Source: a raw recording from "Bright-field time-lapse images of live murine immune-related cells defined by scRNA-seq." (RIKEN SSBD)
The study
Single live mouse cells were filmed in bright field, then isolated with an automated cell picker and profiled by single-cell RNA sequencing, which gave each cell its type. One set covers three cell lines (T cell, leukemia, hematopoietic progenitor), imaged as a mixture (inferred from the file name); another covers primary blood CD4+ T, CD8+ T and B cells.

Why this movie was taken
It is one of many single-cell recordings in a collection linking a live cell's appearance to its sequenced type. This cell was assigned to the hematopoietic progenitor line. Nikon Ti2-E inverted microscope, 20x objective, one focal plane, greyscale transmitted light; brightness is optical contrast and depends on focus, not a reporter. Single panel, 30 frames, 1 min apart, 0 to 29 min. The field is a 32 x 32 µm crop, enlarged 4x to 0.08 µm per pixel, with one fixed contrast and no frames dropped or averaged. The crop appears to be re-centred on the cell in each frame (inferred), so travel cannot be read from its position. No treatment, stimulus or control is recorded; medium, temperature and substrate are unknown.

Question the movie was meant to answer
What do the outline, internal texture and behaviour of this cell look like over 29 min, and do they change?

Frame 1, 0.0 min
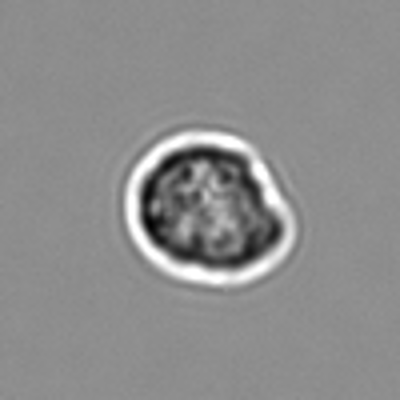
This is a single mouse hematopoietic progenitor-line cell, its identity assigned afterwards by sequencing, and it is about 12 µm across. Cells of this kind generally grow in suspension or loosely attached, with a large nucleus filling most of a thin shell of cytoplasm. Beneath the plasma membrane, an actin-myosin cortex sets the outline: even tension rounds the cell up, while local weakening of the cortex or local actin polymerisation lets the surface bulge. The recording asks whether this outline and interior hold steady or remodel over half an hour without any recorded stimulus.

At the start the cell appears intact, with a sharp, continuous refractile edge and a richly textured interior, which argues against a lysed cell. It is not fully round: most of the margin is smoothly curved, but one side is flattened to slightly concave and ends in a blunt shoulder filled with dense material. That asymmetry suggests uneven cortical tension or a broad protrusion, perhaps an early sign of polarity, though one frame cannot tell a moving bulge from a fixed shape. The dark and pale patches inside probably mix nuclear chromatin, nucleoli and cytoplasmic organelles; without a label, and with no clear nuclear boundary, I cannot assign them individually.

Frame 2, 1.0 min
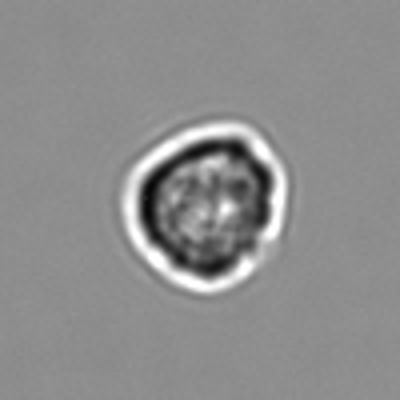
The cell is remodelling its surface within a minute, so the blunt shoulder was not a fixed feature. The shoulder has gone, the flattened side next to it now bows outward, and the cell has drawn into a more angular outline with a new blunt corner beyond the old flat face. Overall size is about the same, so this looks like redistribution of cytoplasm rather than swelling or shrinkage. Shifting cortical actomyosin tension, retracting one bulge while another region yields, would work at this speed, but a loosely attached cell rolling over could also present a different profile, and the reshuffled interior fits either.

Near the former shoulder, the refractile edge is interrupted by a small notch with a faint, low-contrast fringe outside it. This may be a thin protrusion or small bleb beginning there, or membrane tilted out of focus. The rest of the rim and the dense interior persist, which argues against rupture.

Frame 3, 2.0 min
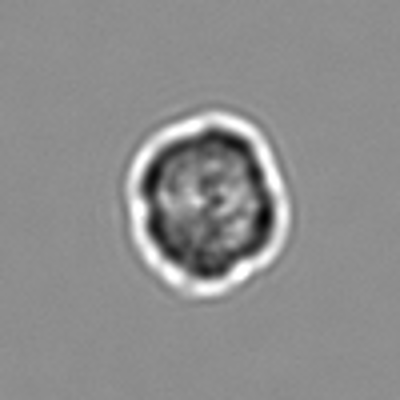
The cell keeps reshaping its surface, now as several shallow lobes around the margin instead of one dominant bulge. The break in the rim has closed: where the notch and faint fringe lay, a rounded, dense-edged lobe now sits beside a remaining dent. That supports the earlier reading of a small bleb or protrusion that has since filled with cytoplasm, although membrane coming back into focus would also restore the edge.

The angular corner has softened, a low peak has formed nearby, and the opposite flank has gained a slight dent, leaving the cell a little longer than wide. Dents alternating with bulges suggest patches of stronger and weaker actomyosin tension pushing cytoplasm around locally. No single front dominates, so this looks more like unpolarised surface activity than committed migration. Rolling remains possible, because the interior pattern has also rearranged and its brightest spot cannot be matched between frames.

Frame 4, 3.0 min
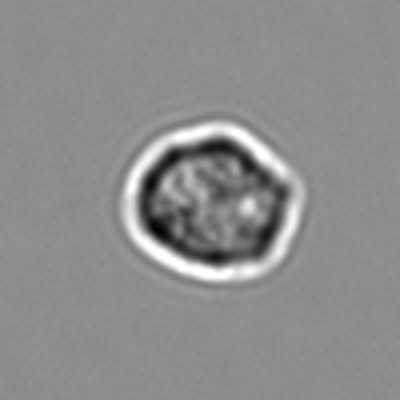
The cell has smoothed out its shallow lobes and now bulges mainly toward one blunt corner, so its surface activity is, for the moment, more one-sided. The lobe and neighbouring dent seen a minute ago are gone from their old places, and much of the margin is evenly curved. Dense material reaches into the corner, which sits at the end of a straightened flank. Local cortical weakening or actin-driven pushing there, with tension evening out elsewhere, could produce this within a minute.

The long axis has also swung by roughly a right angle with little change in overall size. That could mean cytoplasm was redistributed, but it strengthens the case for the cell turning: the corner might be the old lobe carried round, although the outlines match only partly. The rim is fainter at the corner's tip, suggesting thin or tilted membrane, yet it stays continuous. One frame of asymmetry does not establish a leading edge.

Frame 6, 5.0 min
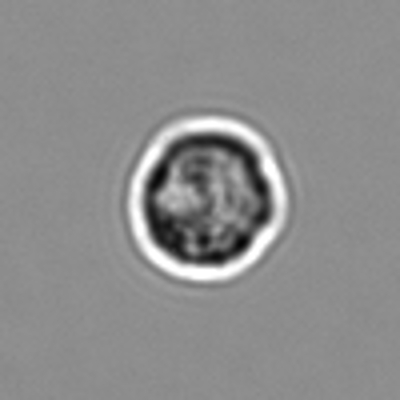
The cell withdrew its corner and rounded up within a minute, then began to deform again, so the one-sided bulge was transient and not a leading edge. At 4 min the margin was almost smooth, the faint tip had gone and the dark band inside the rim was nearly even. Inside, a bright spot beneath the old corner and part of the grain pattern stayed in nearly the same places from 3 to 4 min, so the cell barely turned: the corner was drawn in, not rolled out of view. By 5 min a shallow dent flanks a low bulge on one side, with slighter flattening elsewhere. A cortex that tightens evenly and then yields in patches would do this, as actomyosin does in other blebbing or rounded cells.

The interior now looks sorted: coarse dark and bright grains gather at one pole, with a smoother, paler region filling the rest. Probably this is organelle-rich cytoplasm beside an off-centre nucleus, but no nuclear border confirms it. Because this pattern was absent a minute earlier, turning or a change in focal level may have exposed it.

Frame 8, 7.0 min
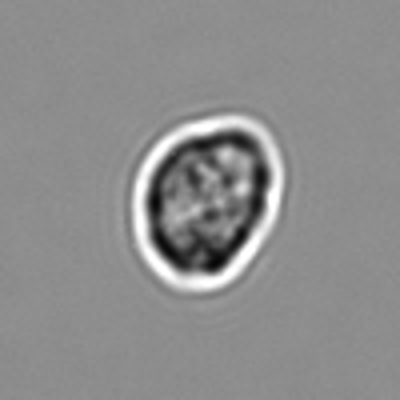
The cell went from scattered surface bulging to elongation of the whole body. At 6 min it was still nearly round, but two small, faint-edged bulges had risen on opposite flanks, each bordered by a dent. By 7 min both were gone, and the cell is an oval with straightened flanks and one tapered end. Its projected area is similar, so the shape change needs no gain in volume. Probably the cortex contracted around the waist and pushed cytoplasm toward the ends, drawing in the bulges. An already flattened cell turning edge-on would also look longer and narrower.

The coarse-grained pole seen at 5 min was lost by 6 min, when mixed grains filled the interior, so my reading of a settled off-centre nucleus is weakened. Some dark material now lies in the tapered end, but nothing shows it is the same material. The rim stays continuous, and a single elongated frame does not establish a migratory front and rear, or division.

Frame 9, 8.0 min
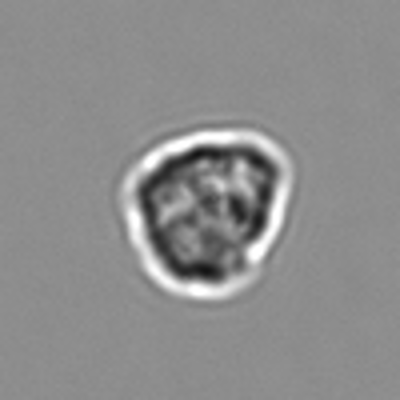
The cell has lost most of its elongation within a minute and gone back to pushing its surface out locally, so the oval at 7 min was neither a lasting polarised shape nor a step into division. Its length has hardly changed but it is wider, taking the length-to-width ratio from about 1.3 to 1.1, with blunt corners on opposite sides. Beside the formerly tapered end, a small new bulge is set off from the adjoining flank by a sharp notch. The profile is about 7% larger; that fits waist tension easing and the body settling a little flatter, but a profile cannot measure volume.

The bulge has a faint edge and lacks the heavy dark band lining most of the margin. It is probably a young bleb, where cytoplasm pushes out membrane that has little cortex beneath it; in other blebbing cells growth takes about 10 to 30 s, and a rebuilt actomyosin cortex then pulls the bleb back over 1 to 2 min (PMC4632591). The other corners are faint-edged too, so thin or tilted membrane could explain part of this look. Turning could have helped widen the outline, and the interior grains are again rearranged, but a tight notch beside a weak-edged bulge points to local deformation.

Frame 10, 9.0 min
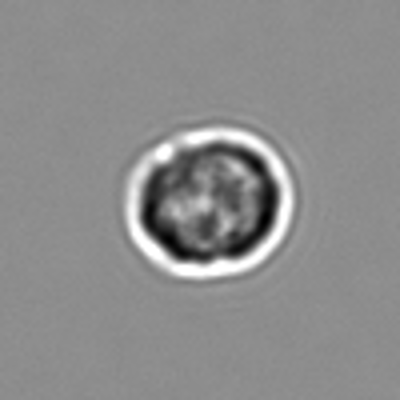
The cell has pulled in its corners and the probable bleb and smoothed its margin, as it did at 4 min, though this time it settles as an oval and not a circle. The margin is now broadly curved with a heavier dark band inside most of the rim, and the sharp notch beside the bulge is gone. Retraction within a minute fits a bleb whose cortex was rebuilt and contracted, but the same frame interval could hide a turn of the cell. The profile has shrunk by about 9%. A cell that contracts its cortex also becomes taller, which would shrink its profile and strengthen edge refraction without volume loss, though a focus shift could add to the contrast.

Smoothing is incomplete: a shallow dent remains on one side, and on the roughly opposite flank a bright spot marks a small crease where the dark band thins. That may be a new weak patch in the cortex, or the old notch carried round by rolling. Alternating smoothing and bulging fits fluctuating cortical tension, with no lasting front.

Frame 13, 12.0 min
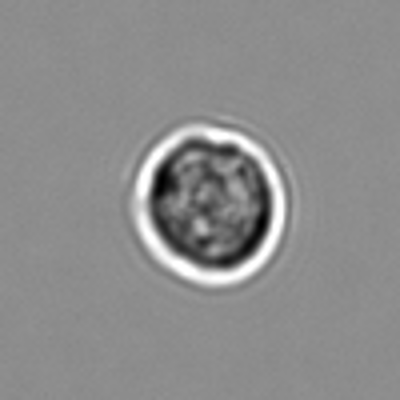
The cell keeps deforming its surface, but gently: for these three minutes it stays compact, with shallow dents and blunt corners instead of the marked elongation at 7 min or the notched bulge at 8 min. The crease at 9 min was gone a minute later without a distinct bleb in its place, so it was not a lasting weak spot. The cell was a fairly even oval at 10 min, squarer with flattened flanks at 11 min, and is now only slightly oval, with a small dent beside a low corner at one end.

Its profile has drawn in by about a tenth since 11 min, to the smallest so far, and its weak long axis lies nearly across the 9 min axis. Probably the actomyosin cortex has tightened overall and the body stands taller while patches still yield, although rolling or a focus change could also alter the profile and swing the axis. The interior looks finer-grained at 10 and 12 min than at 11 min; turning or a focus change could do this, so it is weak evidence for organelle rearrangement. The continuous rim indicates an intact cell, still without a stable front.

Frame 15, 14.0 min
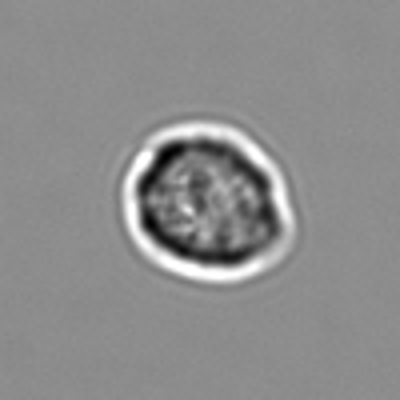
The cell has gone from mild reshaping back to a clearer one-sided bulge. By 13 min the small dent and low corner had gone, leaving a compact, slightly angular outline with a blunt corner on one flank. By 14 min the body has lengthened toward a corner on that same side, with a shallow dent beside it. The dark band lining the margin thins at the tip, where the rim is also faint, and grainy cytoplasm reaches into it. Probably a patch of weakened cortex is yielding to internal pressure, although actin-driven pushing or tilted membrane could look similar.

The 13 min corner may be the start of this bulge, but rolling between frames could equally have brought a different region into profile. A small crease interrupts the rim roughly opposite, so the surface is deforming in more than one place. The resemblance to the transient corner at 3 min cautions against calling this a leading edge. Projected area changes little, which fits cytoplasm being redistributed rather than swelling.

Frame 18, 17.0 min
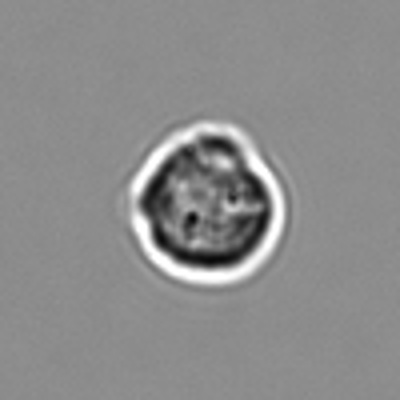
The cell turned its 14 min bulge into a broad end and then deformed elsewhere, so that faint tip was another transient. By 15 min the tip had become part of a blunt end with an evenly bright rim and a dented flank, and the body was clearly elongated, about 1.2 times longer than wide. At 16 min the end facing away from it had drawn into a point with a fainter rim. The long axis swung by about 30° from 14 to 16 min in a constant sense, so slow turning may have shifted these sites. The main body is now rounder and its profile about a tenth smaller than at 14 min. A small dome sits close to where the point was, marked off by a notch and a dent, and a second, sharper peak with a faint rim and its own notch projects from a neighbouring flank.

The point probably became the dome as cortical tension rose in the body and pushed cytoplasm through weaker patches, as in other blebbing cells; two peaks at once suggest more than one patch yielded, though rolling could still have brought a different region into profile. The bright patch at the dome's base may be granule-poor cytoplasm or light focused by the constriction. Sharp dark spots inside could be vesicles or granules, but a focal shift could also have revealed them. The rim remains continuous, with no lasting front.

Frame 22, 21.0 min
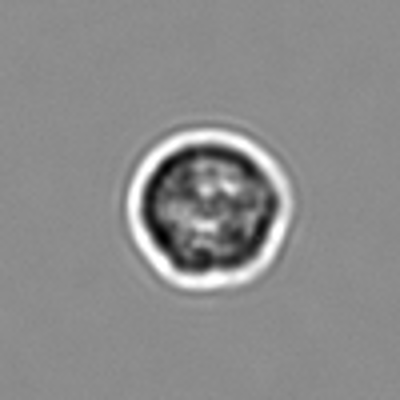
The cell reabsorbed its 17 min dome within a minute and has since stayed compact, yielding only at small patches of its margin. At 18 min it was bluntly angular with a thick, nearly continuous dark band inside the rim. By 19 min it was a smooth oval tapering to one faint-edged tip, where that band was interrupted. At 20 min a fainter corner lay beyond the tip's old place, on a neighbouring flank beside a small dent. The long axis had swung by about 35° in the same sense, and the 19 min outline turned by that amount resembles the 20 min one, so the corner may be the same weak tip carried round. The cell is now nearly circular, with a low lobe and crease at one end and another faint corner to the side.

Probably cortical tension is high enough to limit bulging while weak spots open and are repaired, as in other blebbing cells. In-plane turning could make one lasting spot look like several, and the interior grains do not settle which occurred. The sharp dark spots of 17 min could not be followed to 18 min, which weakens their reading as distinct vesicles. The profile grew by about 7% as the dome went, then changed little, and no lasting front has formed.

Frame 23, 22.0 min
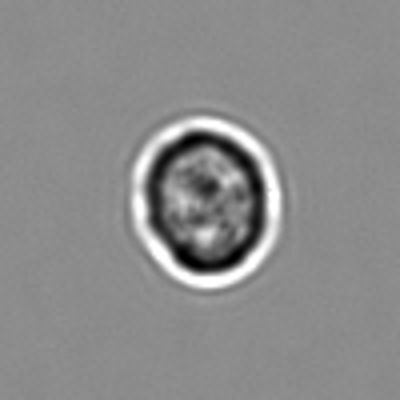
The cell has smoothed away its weak patches and drawn into a short oval, so the 21 min crease, low lobe and side corner were again transient. The flank that carried the faint corner is now evenly curved. The dark band inside the rim is unbroken and clearly thicker, and only shallow flattening remains on the opposite flank. Probably the cortex was restored at those patches and tension evened out, with slightly more squeeze around the waist pushing cytoplasm toward the ends. Projected area is about the same or marginally smaller, so no volume change is needed.

A thicker band would fit a taller, steeper-sided cell, but a focus shift would also thicken it. The paler interior, with one dark clump and one bright patch that cannot be matched to earlier grains, has the same ambiguity. Rolling could likewise have carried the corner and crease out of profile. Compared with the tapered oval at 7 min, this elongation is milder and blunt at both ends, with no sign of a front.

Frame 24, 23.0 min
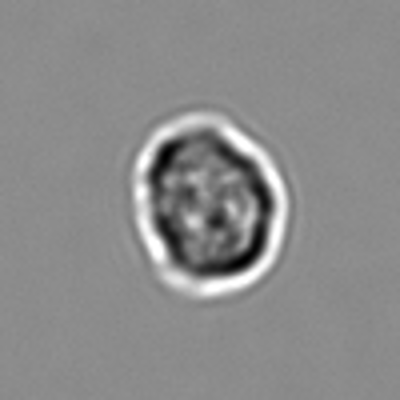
The cell's even margin lasted no more than a minute: its surface is yielding again, this time at both ends of the short oval. One end has become a low, blunt cap where the rim dims and the dark band inside it nearly disappears, and the flank beside it has gone flat to slightly concave. At the other end, a small faint-edged corner has formed off to one side. Probably cortical tension raised the pressure inside, and cytoplasm pushed out wherever the cortex was weakest, as in other blebbing cells. Neither bulge is pinched off by a sharp notch, so these are weaker bleb candidates than the 8 min bulge.

The long axis has hardly moved, so a large in-plane turn is not needed, though rolling about that axis could still explain the reshuffled grains. The band is thinner over much of the margin, so focus or cell height may also have changed. Two opposed weak patches argue against a single leading edge.

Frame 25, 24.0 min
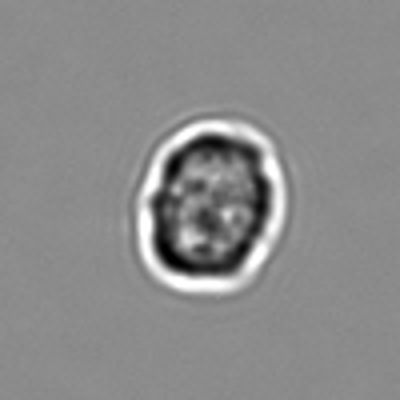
The cell has mostly turned as one body over this minute, and has not opened new weak sites. Its long axis swung by about 30° in the plane of view, and the 23 min outline turned by that amount fits the present one closely. The blunt cap and the flat-to-concave flank beside it now appear as a low shoulder bounded by a dent, and the uneven flank near the other end has come round as a shallow kink. Two dark clumps inside have turned through a similar angle at nearly the same spacing, about 3 µm, so interior and surface moved together. A loosely held cell could be turned by slight motion of the medium or by its own shifting contacts; nothing here says which.

Some remodelling came on top of the turn. The rim over the old cap is brighter and its dark band restored, the faint corner at the other end has firmed into a curved margin, and the dent beside the shoulder is deeper. Probably the cortex was rebuilt over the weak patches while neighbouring cortex contracted, as in other blebbing cells, although a slight tilt or focus shift could also strengthen the rim. The profile is about 6% smaller, and no lasting front has formed.

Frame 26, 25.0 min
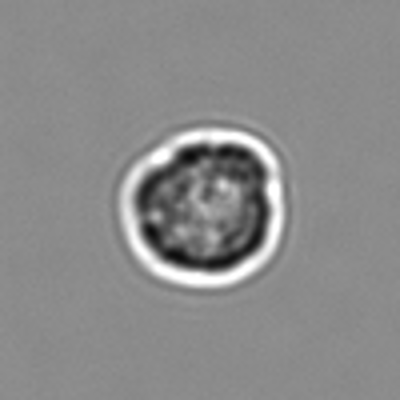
The cell has given up its short oval and widened into a rounder body, with one flank pushed out as a broad, low bulge. The bulge has a paler rim and a thinner dark band, and a dent with a bright crease separates it from the neighbouring margin. The cell has probably kept turning: this crease and the dent on the opposite flank lie about 20 to 30° further round than the kink and dent of 24 min, both in the sense of the last turn. If they are the same sites, two constrictions persisted and the bulge rose on the stretch next to one of them. Probably tension around the waist eased there, and cytoplasm flowed back from the ends into a yielding patch of cortex. Length fell by about 1 µm as width rose by as much at similar projected area, which fits redistribution.

The paired dark clumps can no longer be matched, so the interior neither confirms nor excludes the turn, and some rolling out of plane is likely. The bulge is wide rather than sharply pinched, making it a weaker bleb candidate than the one at 8 min.

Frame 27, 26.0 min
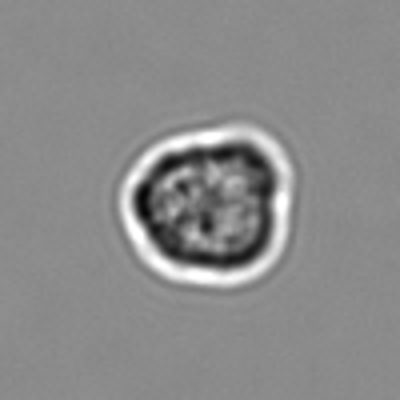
The cell now pushes out on two sides of its body, with the newer growth away from the 25 min bulge. That bulge still projects but has firmed up, with a brighter rim and a heavy dark band at its blunt end, and the crease beside it has smoothed into a nearly straight flank. Across the body, a low rounded shoulder present a minute ago has grown beside the persisting dent, and its rim has turned paler. Probably tension rose along the straightened flank and cytoplasm moved into a weaker patch, although tilted membrane would also look pale. The profile is about 6% larger, so some flattening of the body may have added to the spread.

The dent lies about 10° further round than at 25 min, in the same sense as before, and the rest of the outline stays nearly in register. If it is the dent first seen beside the cap at 23 min, it has lasted four frames while being carried about 60° with the turning cell, which suggests a constriction belonging to the cell surface and not to a fixed point in the dish. Two dark spots stand out inside, but they cannot be traced to 25 min, so rolling or a focus change remains possible.

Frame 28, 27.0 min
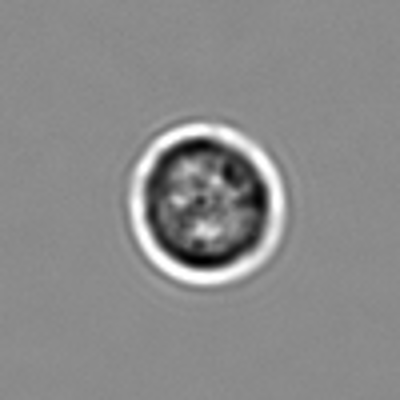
The cell has pulled in its shoulder and blunt end and rounded up, giving one of the smoothest outlines so far. The dent that seemed to travel round with the cell has filled out too, so if it was one site, its constriction was held for only a few minutes and was not a fixed feature. Only slight flattening remains on a few flanks. Probably the actomyosin cortex was restored over the pale shoulder and tension evened out around the margin, drawing cytoplasm back into the body, as when blebs retract in other cells.

The profile has shrunk by about 11%, which fits a rounder cell standing taller without losing volume. Rolling could hide a shoulder or dent, but would not easily produce such even smoothing alone. A dark wedge now reaches inward from the margin near the old dent, perhaps dense cytoplasm left there, but the interior grains cannot be matched and a focus change could reveal it. The unbroken rim indicates an intact cell, and earlier roundings were brief.

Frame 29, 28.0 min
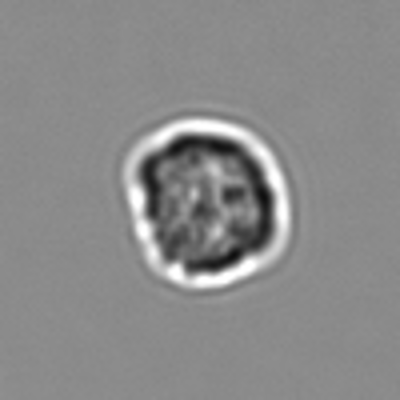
The cell's smooth rounding lasted no more than a minute, and its surface is again yielding in several places at once. Two blunt shoulders with paler rims now project on roughly opposite sides, each bordered by flattened or slightly dented margin, and a third pale-rimmed corner stands between them. Probably the tension that rounded the cell raised its internal pressure, and cytoplasm pushed out wherever the cortex was weakest, as in other blebbing cells. None is sharply pinched off, and their spread around the margin again argues against a single front.

The flank leading to the third corner has straightened; its rim is beaded with bright spots, and the dark band inside fades toward a bright crease. This may be a finely wrinkled or thinned cortex, although tilted membrane could look similar. The profile is about 12% larger, which fits a cell settling flatter after rounding, without volume gain. The dark wedge at 27 min is gone; a clump now lies inward of its site, but rolling or a focus change prevents a secure match.

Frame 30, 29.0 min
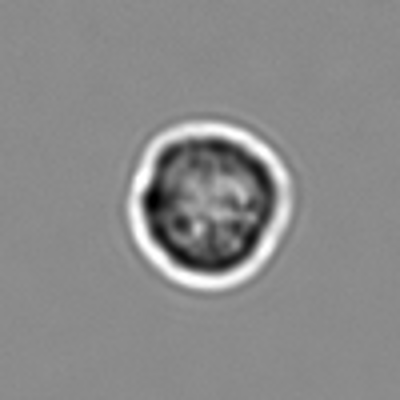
The cell has drawn in its shoulders and mostly rounded up again, ending the recording intact. The straight flank whose rim was beaded at 28 min is now evenly curved, with a continuous bright rim and a restored dark band, so any cortical thinning or wrinkling there was brief. Probably actomyosin reassembled beneath it and tension evened out, though rolling could have brought a smoother region into profile. Rounding is incomplete: one flank keeps a shallow dent beside a very dark patch at the margin, and a low, paler-rimmed corner remains roughly opposite. The dark patch may be dense cytoplasm or a local fold. The middle of the cell looks paler and smoother, but turning or a focus shift could explain this.

Over 29 min, the cell repeatedly bulged and smoothed without visible division, lysis or a lasting front. Its profile stayed within about 9% of its mean and tended to be larger when the outline was irregular and smaller when it was smooth, with no sustained growth or loss. This fits fluctuating cortical tension in an unpolarised cell that alternately flattens and draws up, but without a label or control neither the mechanism nor a progenitor-specific behaviour can be established.

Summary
This hematopoietic progenitor-line cell behaves like a pressurised body enclosed by a contractile actomyosin cortex. Probably, even tension smooths and rounds it, while local cortical weakness lets cytoplasm push the surface out until the cortex is rebuilt. Its one-sided shoulder at 0 min was gone by 1 min, and lobes and corners followed until it drew in a corner and rounded at 4 min. It elongated at 7 min, raised a notched, probable bleb at 8 min and smoothed to an oval by 9 min. Gentle reshaping followed, then a one-sided bulge at 14 min, an elongated body at 15 min, and a dome with a second peak at 17 min, gone by 18 min. It was nearly circular at 21 min, formed a smooth short oval at 22 min and yielded at both ends at 23 min. By 24 min it had turned by about 30° in the plane, carrying its dents and inner grains with it. It pushed out on one side at 25 min and two at 26 min, rounded at 27 min, bulged in three places at 28 min and was mostly round at 29 min. Its profile, about 135 µm² to the outer rim, varied within about 9% of that mean and tended to be smaller when the outline was smooth. Flattening and drawing up would explain this without volume change, though volume was not measured.

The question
Partly answered. The outline clearly changes: the cell is one-sided at 0 min, oval at 7 min, domed at 17 min, dented at 24 min and nearly round at 29 min. Its behaviour is repeated, short-lived bulging and smoothing, with an intact rim and no visible division, lysis or lasting front. The interior stays grainy but its pattern can be followed with some confidence only from 3 to 4 min, without turning, and from 23 to 24 min, with turning. The apparent sorting at 5 min, dark spots at 17 min and paler middle at 29 min cannot be assigned to structures or separated from rolling and focus. Re-centring hides travel. In companion recordings, two other cells of this line also stay compact with short-lived corners, a third recording shows an elongated, ruffling cell touching a neighbour, and a T-line cell also raises brief corners. The behaviour is therefore neither universal in this line nor clearly specific to it.

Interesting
1. The cell repeatedly smoothed its outline (4, 9, 19, 22 and 27 min) and soon deformed again, and its profile tended to shrink when smooth. This could reflect cycles of cortical tension and pressure release. I am confident of the shape changes, but not of a rhythm or cause: how round the cell is in one frame does not predict the next, and blebs in other cells grow in 10 to 30 s and retract in 1 to 2 min (PMC4632591), too fast for one frame a minute. Filming every few seconds with actin and myosin reporters, with and without a myosin inhibitor, would test it.

2. Remodelling and turning both occur. From 3 to 4 min the outline changed while the grains stayed in place, so the corner was truly withdrawn; from 23 to 24 min outline and grains turned together by about 30°. Some bulges that seem to change sides may therefore be one site carried round, so the apparent switching is weak evidence about polarity. My confidence in these two intervals is good, but low elsewhere. Surface beads or fast three-dimensional imaging would separate them, and a chemoattractant gradient would test whether the cell can polarise.

3. A dent seems to have lasted from 23 to 26 min while moving about 60° round with the turning cell, then filled by 27 min. It could be a local contractile patch or membrane fold. My confidence is low to moderate, because the interior confirms the turn only over the first of these minutes. Membrane and myosin labels, or laser ablation at the dent, would distinguish these.

